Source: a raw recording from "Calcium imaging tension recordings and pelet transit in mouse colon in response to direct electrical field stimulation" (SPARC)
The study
Colons from adult mice of each sex were excised, flushed, placed in a sylgard-lined dish and perfused with oxygenated Krebs-Ringer at 35 degrees. The authors stimulated the colon electrically to study effects on motility, using calcium imaging, tension recording and pellet transit.

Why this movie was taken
It is one of many recordings of the middle colon made while the proximal colon was stimulated (20 Hz, 10 s); others image nitrergic neurons or interstitial cells of Cajal. Here GCaMP6f is in cholinergic (ChAT) myenteric neurons; grey is GCaMP, brighter when calcium rises. Single widefield panel, gamma 0.8. 479 frames, each the mean of 5 camera frames, so about 0.3 s apart, from 0 to about 143 s if 0.060 in the file name means seconds per frame. Averaging blurs fast signals. Stimulus onset is not given in the file name, and the scale is uncertain. Movement and bleaching are not corrected, so tissue shift or focus change can alter brightness. One contrast is used throughout. The recording was not chosen for what it shows and may be uneventful.

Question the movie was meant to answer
Does calcium in cholinergic neurons of the middle colon, or the position of the tissue, change during the recording with proximal stimulation, and if so when and where?

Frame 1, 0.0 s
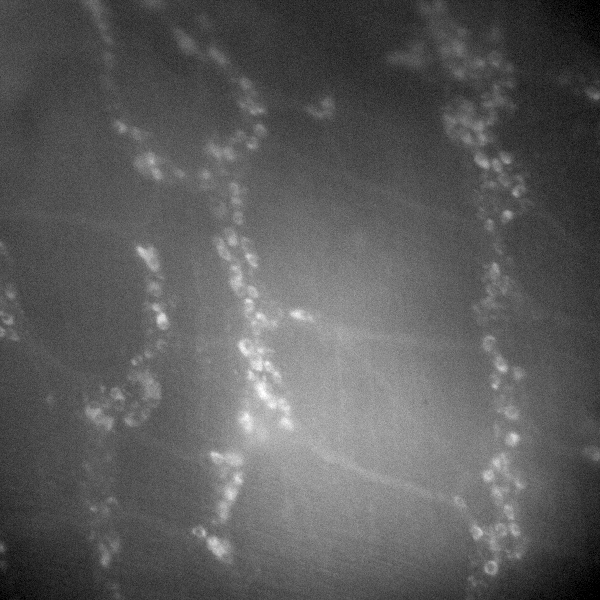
The cholinergic neurons of the myenteric plexus lie between the circular and longitudinal muscle of the colon, and here they form long, narrow ganglia linked by thinner nerve strands. In mouse colon such ganglia usually run around the circumference, so these rows probably follow the circular muscle. ChAT neurons include excitatory motor neurons, which release acetylcholine (often with tachykinins) onto muscle and interstitial cells, as well as interneurons and intrinsic sensory neurons that carry signals along the gut. Firing opens voltage-gated calcium channels, so GCaMP6f should brighten in active cell bodies and fibres. Proximal stimulation tests whether excitation travels through these pathways to the middle colon, and whether contraction or passive pull then moves the tissue.

At this moment the ganglia are separated and many somata are resolved. Several appear as rings, as expected when GCaMP fills the cytoplasm but is largely excluded from the nucleus, which suggests healthy neurons. Faint strands, probably axon bundles, cross from the central ganglion toward its neighbour. Some neurons are brighter than others, but one frame cannot separate higher calcium from more indicator, overlapping cells or better focus. I take this as a provisional baseline; neither firing nor contraction can be judged yet.

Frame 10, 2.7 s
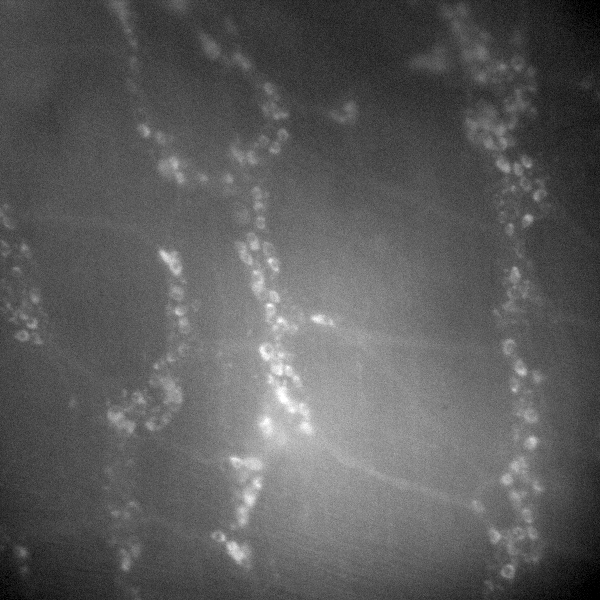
The middle colon is being carried along its probable long axis, across the ganglion rows. All rows and their connecting strands move together, slowly at first, then faster from about 0.6-0.9 s and still going at 2.7 s. Neurons in the left rows travel slightly farther than those in the right one, so the wall between them has probably shortened a little. Longitudinal muscle could do this, but so could pull from contraction elsewhere, and stimulation cannot be assumed to have begun.

One neuron in the ganglion left of the central row dims within about the first second and stays dim, while its immediate neighbours hold their brightness and stay in focus. That fits calcium being cleared after a burst of firing, probably begun before recording, so the opening frame was not a fully resting baseline. Most other somata show no clear change, so there is no sign of coordinated cholinergic activation driving this movement here.

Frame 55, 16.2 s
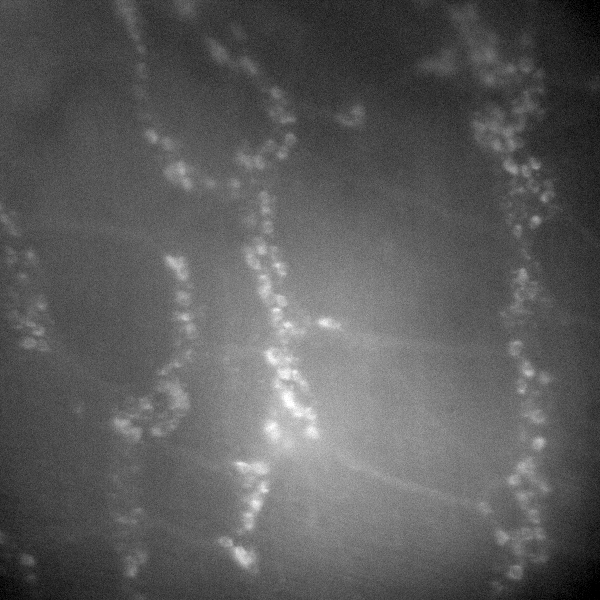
The middle colon's wall is rocking back and forth rather than drifting one way. The ganglia move farther toward the right-hand row, peaking near 6 s at about 4-6% of the central-to-right gap beyond their position at 2.7 s, with the lower ganglia going farthest. They fall back by about 8 s, hold until roughly 10 s, slip back again by 13.8 s, and are displaced once more by 16.2 s. Compared with 2.7 s, all rows have shifted by a similar amount across their length, so the net displacement gives no clear further shortening. The left rows have also slid along their own length while the right row hardly has, suggesting slight shear or twist. Weak rhythmic muscle activity, perhaps paced by interstitial cells of Cajal, could produce this, as could pull from contraction elsewhere.

The wall moves in depth too: cytoplasmic rings are crisp from 9.6 to 13.8 s, then blur across most ganglia at 16.2 s. Apparent brightness changes therefore mostly follow focus. No group of cholinergic neurons brightens durably beyond this, so the rocking has no visible counterpart in somatic calcium, although brief or weak firing could be missed.

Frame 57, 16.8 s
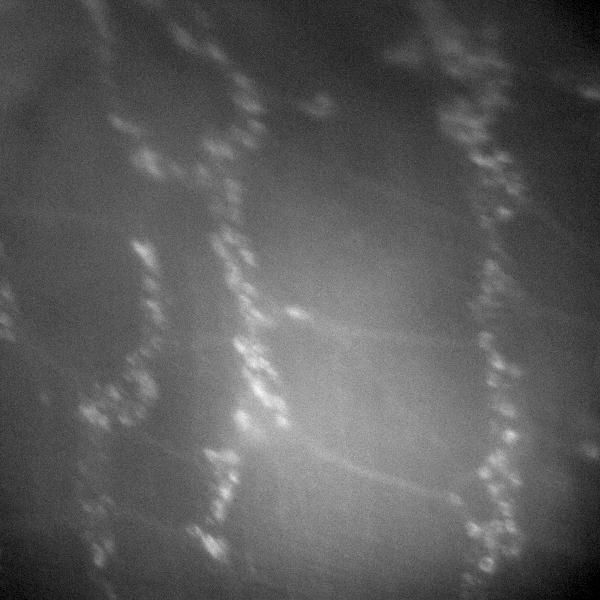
The middle colon's wall is jerked back the other way, left along its probable long axis, much faster than the earlier swings. All ganglion rows and their strands start together and travel about an eighth of the gap between the central and right rows within 0.6 s. The left rows go slightly farther and slide more along their own length, and the lower right row's somata nearly regain their outlines by 16.8 s while the left ones are still smeared, so the wall is probably being slightly stretched and sheared. Such near-uniform, abrupt motion fits a pull from contraction elsewhere, or elastic recoil after relaxation, better than local shortening. Proximal stimulation is an unlikely trigger: in other recordings made with this protocol the neurons first respond together near 37 s, so this jerk is probably spontaneous.

No cholinergic ganglion clearly brightens: somata dim and streak because they move within each averaged frame, and neurons appearing at the right edge were carried into view, not switched on. Brief firing could be hidden by this smear.

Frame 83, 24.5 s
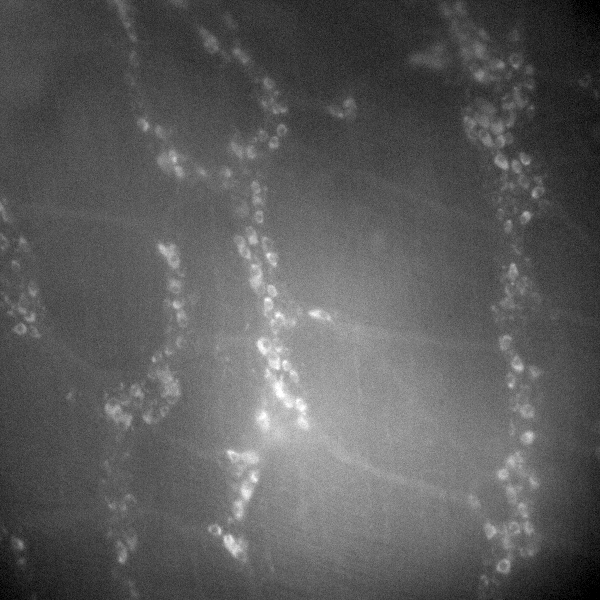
The middle colon's wall completes its first jerk in two steps before it relaxes. The leftward travel pauses near 17.4-17.7 s, then resumes and peaks at about 18.5 s. The upper ganglia are carried about 8-10% of the central-to-right gap beyond their position at 16.8 s, the lower ones only 2-3%, while every row slides along its own length. The return starts at once, is fast until about 20 s, and slows to a creep by 24.5 s. The upper ganglia also recover farthest, so the wall was sheared between its upper and lower ends and that shear is easing. A fast pull followed by several seconds of return fits contraction elsewhere that then relaxes, though a slow local longitudinal shortening is also possible.

Neurons in the left and lower ganglia regain their outlines at each pause in the motion, whereas the upper ganglia stay soft even when they are nearly still, so the upper wall has probably moved in depth. Cytoplasmic rings are crisp across most ganglia from about 20.6 s, and that gain in brightness follows focus. No ganglion or neuron clearly brightens beyond it, so this movement still has no visible cholinergic calcium counterpart here.

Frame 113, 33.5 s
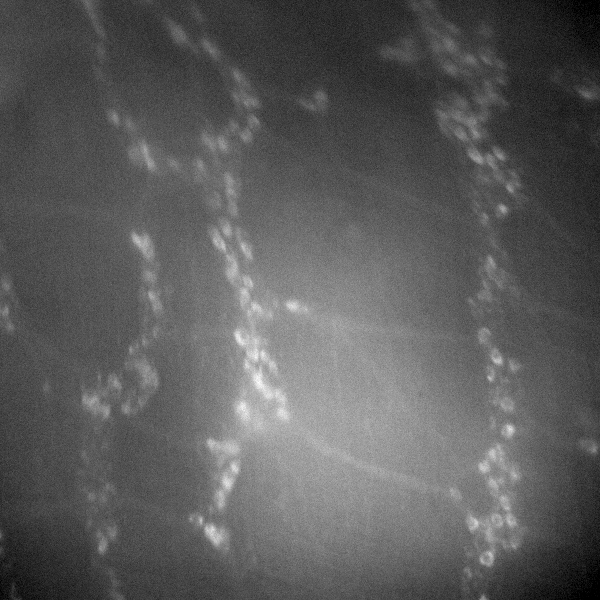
The middle colon's wall is jerked left along its probable long axis a second time, about 16 s after the first. The earlier return continues until 29.0 s, then reverses; by 32.0 s the ganglia have also slid along their length, and between 32.0 and 33.5 s they move quickly left and back past that slide. The upper ganglia travel farther than the lower ones, and somata there are streaked along the direction of motion while the lower right neurons keep their ring outlines, so the wall is being sheared unevenly and is probably still moving. A repeat in the same direction hints at rhythmic contraction pulling from elsewhere, but two events do not establish a rhythm or a link to stimulation.

The lower left neurons fade around 29.0 s and recover as focus returns, and neurons entering at the right edge were carried into view. No cholinergic ganglion clearly brightens before or during the jerk, though brief firing could be hidden.

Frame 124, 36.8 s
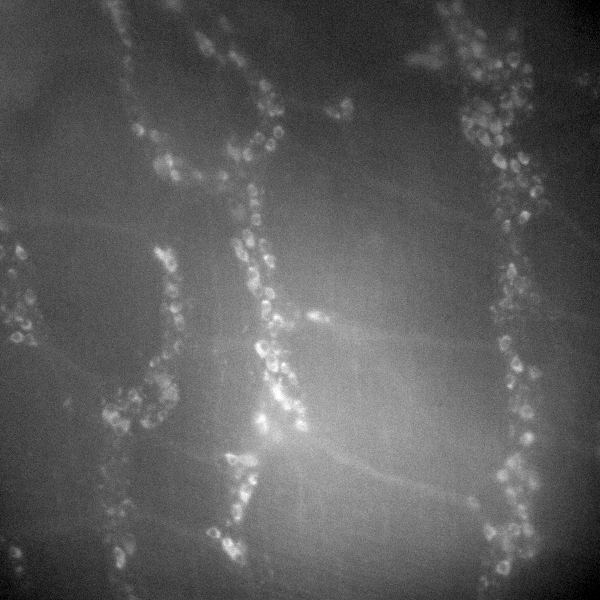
The middle colon's wall finishes its second jerk and is already returning. The ganglia barely shift between 33.5 and 34.1 s, then creep steadily back toward the right-hand row through 36.8 s, sooner than after the first jerk. The upper ganglia, displaced farther by the jerk, also recover more than the lower ones, so the shear is easing, while the spacing between the central and right rows does not change. Relaxation of a contraction elsewhere, with elastic recoil here, would explain this, though local longitudinal muscle could contribute. Left and upper somata regain ring outlines as lower right ones soften slightly, probably because the wall tilts in depth.

One neuron at the lower end of the left row brightens more than twofold from about 34.1 s, stays high until about 35.6 s and fades by 36.8 s without its neighbours. A neuron in the upper central row also brightens briefly at about 35.6 s. Focus does not explain changes confined to single cells, so these are probably brief bursts of firing, perhaps stretch-evoked or spontaneous. No ganglion-wide calcium rise is visible; the leftmost neurons were carried into view.

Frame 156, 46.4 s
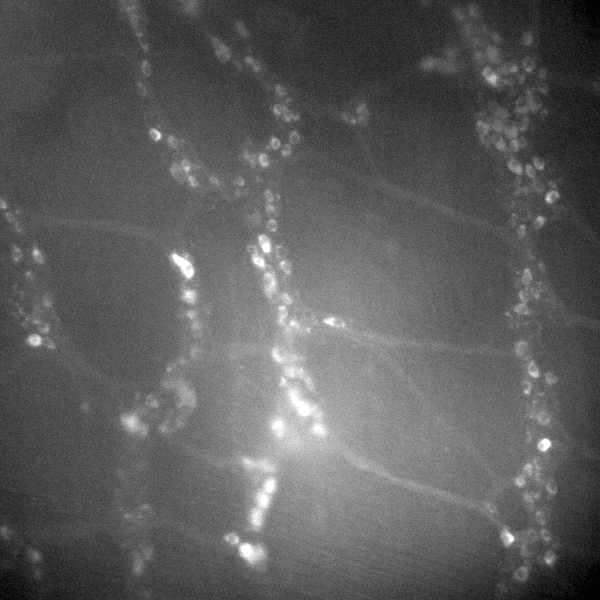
Cholinergic neurons in the middle colon are now activated across several ganglia at once, the first widespread calcium rise in this movie. From about 37.1 s, somata in the left, central and right rows brighten and the connecting strands stand out; by about 40 s roughly a third of the resolved somata are at least half as bright again as before. The wall is nearly still and already in focus, so neither movement nor sharpening explains it.

Recruitment is selective: most of the curved cluster left of the central row changes little, although a neuron at its left end more than doubles. The elongated neuron beside the central row fades nearly to rest by 46.4 s, the lower central chain stays above its earlier level, and one lower right neuron dims, then brightens again.

This is probably the response to proximal stimulation, carried by long descending axons and cholinergic interneurons. Four other recordings with this protocol, three of cholinergic and one of nitrergic neurons, show a rise within about a second of this time, and in mouse middle colon some cholinergic neurons respond within a second of proximal stimulation (PMC11937701). Both earlier jerks would then precede it. The wall settles by 38 s, slips slightly left near 44 s and returns farther right by 46.4 s; row spacing barely changes.

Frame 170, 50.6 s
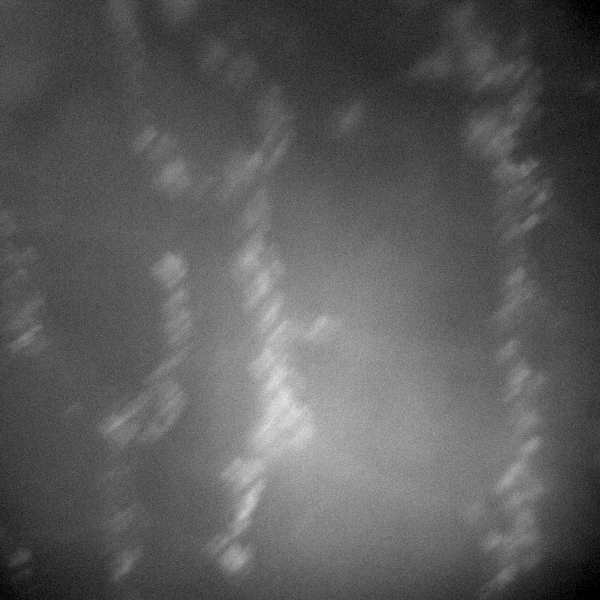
The middle colon's cholinergic neurons fall quiet together just before the wall is jerked a third time. From 46.4 to 50.3 s the ganglia nearly hold position. Many somata are still bright, and the elongated neuron, almost back to rest at 46.4-48.2 s, flares again around 48.8-49.4 s. Between about 49.4 and 50.3 s somata across all the rows dim to near their level before activation, while they are still resolved and moving little, so this is calcium being cleared as firing stops. The activation has lasted about 12.5 s by this clock, close to a 10 s stimulus train plus the decay of calcium, and it ends at about 49-50 s in two other cholinergic recordings and a nitrergic one.

The fast leftward movement starts only after 50.3 s; by 50.6 s every row has moved left and along its length, with somata streaked diagonally. Its spacing of about 17 s from the earlier jerks could be rhythmic. Timing favours an evoked contraction instead, because the wall also jumps at 49.5-51.5 s in four of five comparison recordings. In mouse middle colon, contraction often follows just after proximal stimulation stops (PMC11937701), perhaps as excitation outlasts inhibition of the muscle.

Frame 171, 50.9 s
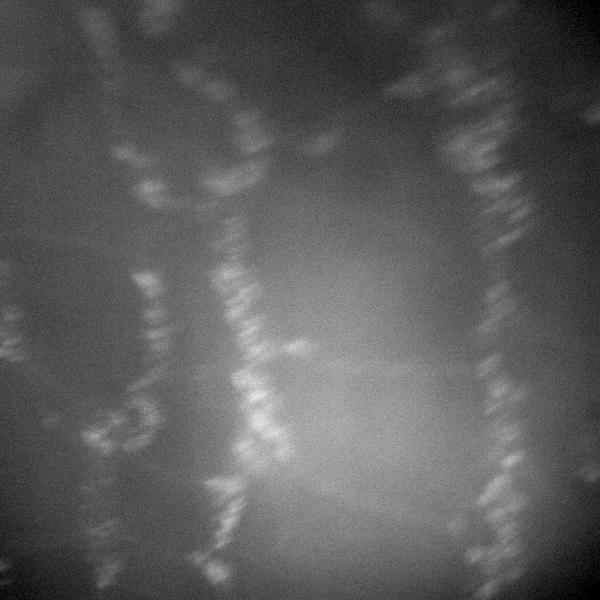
The middle colon's wall is still being pulled through its third jerk, with every ganglion row moving at nearly the same speed. Within 0.3 s the rows move left by about 7-10% of the gap between the central and right rows, while also sliding along their own length. The upper ganglia travel slightly farther than the lower ones, but row spacing changes by only a percent or two. At this moment the wall is therefore mostly carried, with some shear, which fits pull from contraction elsewhere better than strong local longitudinal shortening.

The somata streaks are now flatter, so motion has turned more along the colon's probable long axis. The curved left cluster regains its outlines while the right row stays streaked, but the two travel about equally far in this step, so this is no sign that the pull is easing on the left.

No soma stands out as it did during the activation. The lower central chain was already bright before that activation and is not brighter now, so there is no evidence that its calcium is still raised. The elongated neuron looks more compact because smear is less, and the neurons at the right edge were carried into view.

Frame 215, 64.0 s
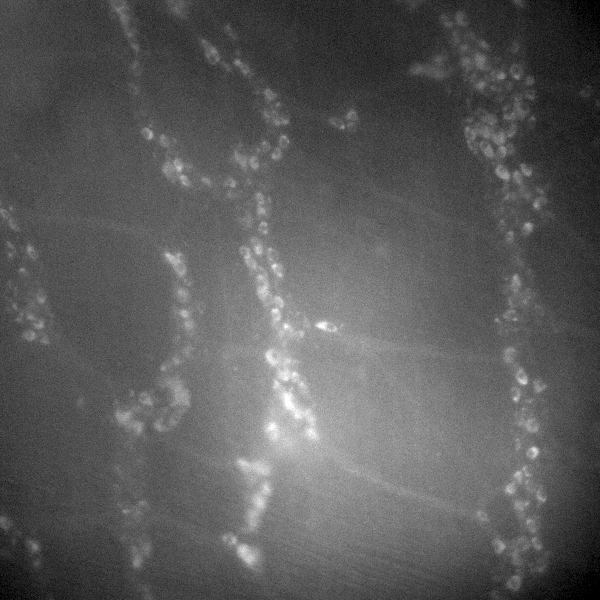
The third jerk carries the middle colon's wall farther left and the wall itself then contracts. By 53.0 s all rows have moved by over a third of the central-to-right gap since 50.9 s, with spacing between rows changing by only a few percent. As the leftward travel peaks, the upper and lower ends of the central and right rows draw together: the ganglia shorten lengthwise by roughly 10-13% around 54 s and regain their length by 55.6 s. Since the rows probably run around the circumference, this fits a brief local circular muscle contraction; tilt may add to it, but alone would need to reach about 30 degrees. The wall also slides along the rows, then returns leftward travel rapidly by 56 s and more slowly afterwards. Every ganglion blurs from about 54 to 56 s as the wall moves in depth, and focus recovers by 57.4 s. Diagonal streaking at 59.5 s marks another brief, fast slide along the rows.

The right row looks brighter at 53.0 s partly because it is carried into the brighter part of the field. When somata are resolved again, including the elongated neuron and lower central chain, they are back at the level held before the activation, so no renewed firing is evident. Calcium rises during the contraction itself could be hidden by blur.

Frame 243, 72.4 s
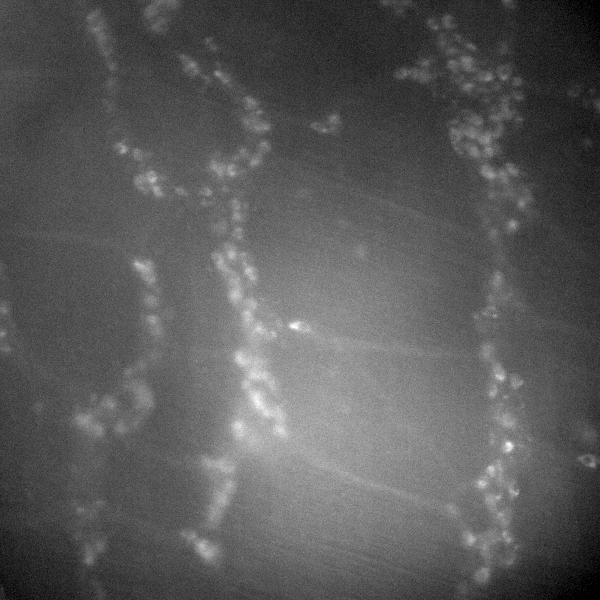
A fourth leftward jerk begins in the middle colon, and the wall also changes shape. First the ganglion rows slide along their length by 65.5 s, the right row by about 15% of the central-to-right gap and the left rows by about half as much. They slip back by 68.2 s and nearly hold still until 70.9 s. By 72.4 s the left rows have then moved farther left than the right one, opening the gaps by a few percent, while the upper and lower ends of the left and central rows have drawn slightly together. Local circular muscle contraction could narrow and lengthen the wall this way, as could passive narrowing under a long-axis pull; tilt may add to it. The interval since the third jerk is about 21 s, longer than before, so the spacing is irregular.

The elongated neuron and lower central chain are no brighter than before the widespread activation, so their brightness reflects their usual level, not lasting calcium elevation. Rings in the left and central ganglia soften as focus shifts, and a neuron beyond the lower right row is carried into view. No new widespread cholinergic calcium rise precedes the jerk.

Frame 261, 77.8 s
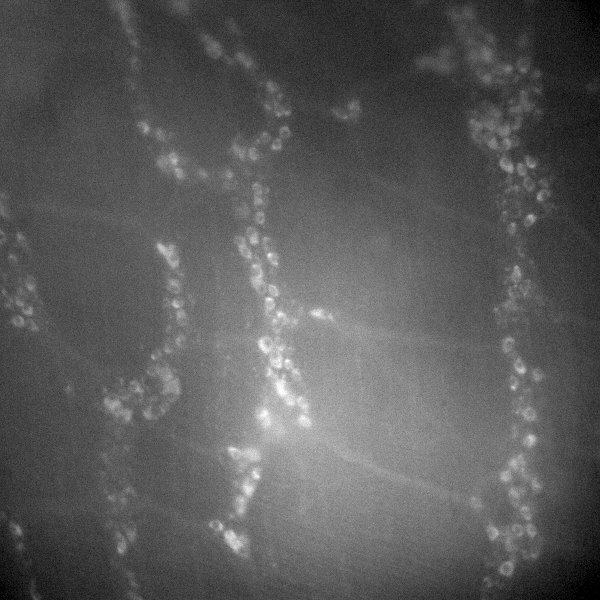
The middle colon's wall relaxes from its fourth jerk in two stages, and the shape change seen then reverses. The first leftward pull has already ended by 73.3 s. A second leftward step follows by 74.2 s and takes the upper ganglia back to about their full displacement, but the lower ones only about half way. A quick return by 75.1 s then gives way to a near-pause and slow creep, ending about a tenth of the central-to-right gap back toward the right row. The left rows recover farther than the right row, closing the gaps, while the upper ends of the ganglia slide farther along their length than the lower ends, undoing their drawing together. This fits relaxing circular muscle or elastic recoil after a pull, although tilt contributes: rings sharpen in the left and central rows as the upper right ganglion blurs.

The lower central chain and the elongated neuron remain at their usual brightness, with fluctuations that follow focus, so neither sustained calcium elevation nor waning of it is evident. The leftmost ganglia were carried into view, and no new widespread cholinergic calcium rise appears.

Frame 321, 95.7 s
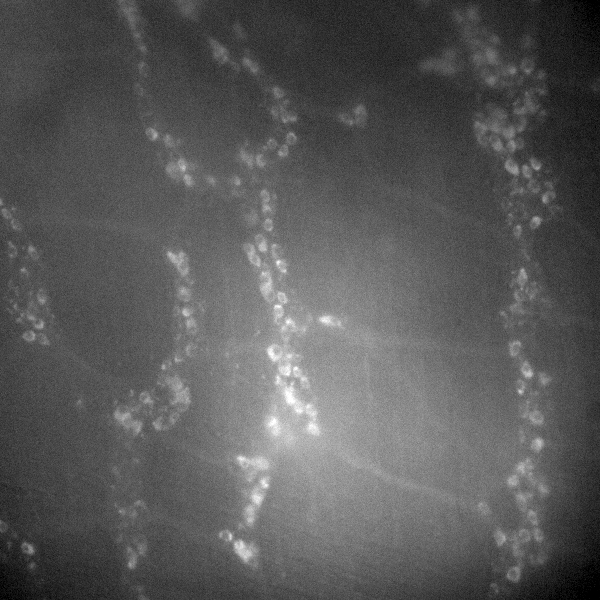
The middle colon's wall keeps relaxing, interrupted by one smaller leftward excursion during which a few neurons fire singly. By 80.8 s all the ganglion rows have slid along their length, and by 83.8 s they have crept toward the right row. Between 83.8 and 86.8 s they go back left, almost to where they were at 77.8 s, and by 89.7 s they have recovered past the lost ground, then nearly hold. This comes about 14 s after the fourth jerk began and covers only some 3% of the central-to-right gap, so it may be a weaker contraction elsewhere. The left and central rows recover farther than the right row, so the residual stretch is probably easing.

A neuron in the leftmost ganglion brightens briefly at about 83.2 s. At about 85.6 s the neuron at the lower end of the left row, another in the leftmost ganglion and one beside the central row brighten for a second or so. These isolated flashes fit sporadic firing, which mouse colonic cholinergic neurons show between contractions (PMC11937701), though the small stretch could contribute. The elongated neuron and lower central chain stay at their usual brightness, and no widespread calcium rise occurs. Faint lines parallel to the rows, probably fine fibres in circular muscle, appear as depth shifts.

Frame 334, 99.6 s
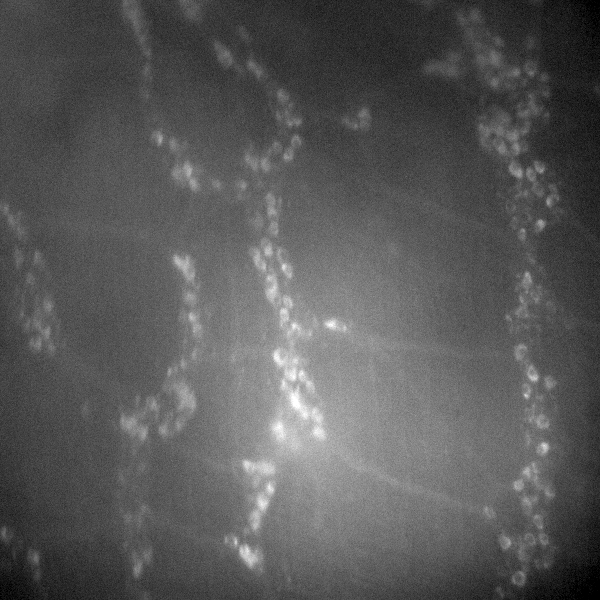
The middle colon's wall rests for about 3 s, then begins a brief movement in the direction opposite to the main jerks. The ganglia hold position until about 98.4 s, shift toward the right-hand row by 99.0 s, and then slide along their own length by 99.6 s. The displacement is only about 3% of the central-to-right gap, but it starts too abruptly for the earlier slow creep. Somata in the left rows are streaked along that slide while most lower right neurons keep their rings, so the wall is probably still moving, with the left side fastest or slightly tilted out of focus. Row spacing barely changes, which again favours traction from elsewhere; a sudden release of residual tension is an alternative.

The cholinergic neurons show no matching calcium rise. The elongated neuron and lower central chain stay bright during both rest and movement, and the curved cluster softens only as it smears. Their steady brightness during the quiet spell shows that it does not require movement, but cannot separate sustained calcium from high indicator content.

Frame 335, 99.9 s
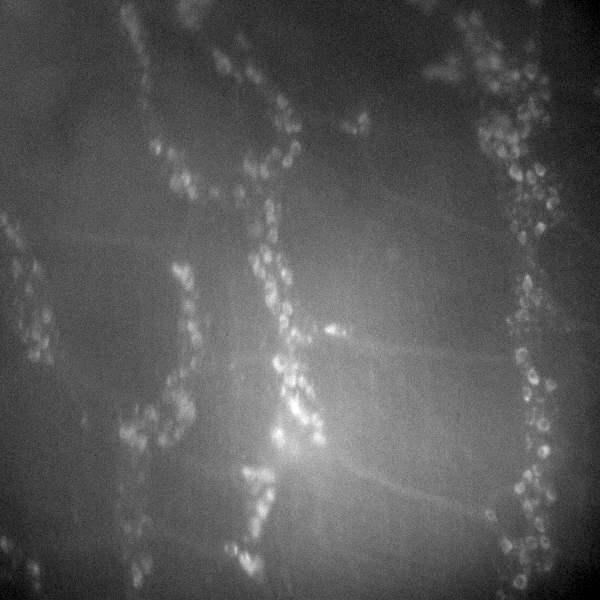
The middle colon's wall is being sheared as its sideways slide continues, with the left side leading. In 0.3 s the left rows and curved cluster move along their own length by about 3-4% of the central-to-right gap, the central row slightly less, and the right row only about half as far or less. Movement toward the right row has largely stopped, and the row spacing barely changes. Because the ganglia probably run around the circumference, this looks like uneven circumferential traction. Circular muscle contracting or relaxing nearer the left side could cause it, as could a slight twist of the whole segment, and the frames cannot separate these. Residual tension being released also remains possible.

The left somata are still blurred while many lower right neurons keep their rings, consistent with faster movement on the left, perhaps with some tilt. The elongated neuron and lower central chain stay bright, and no other neurons clearly brighten, so this shear has no visible cholinergic calcium counterpart.

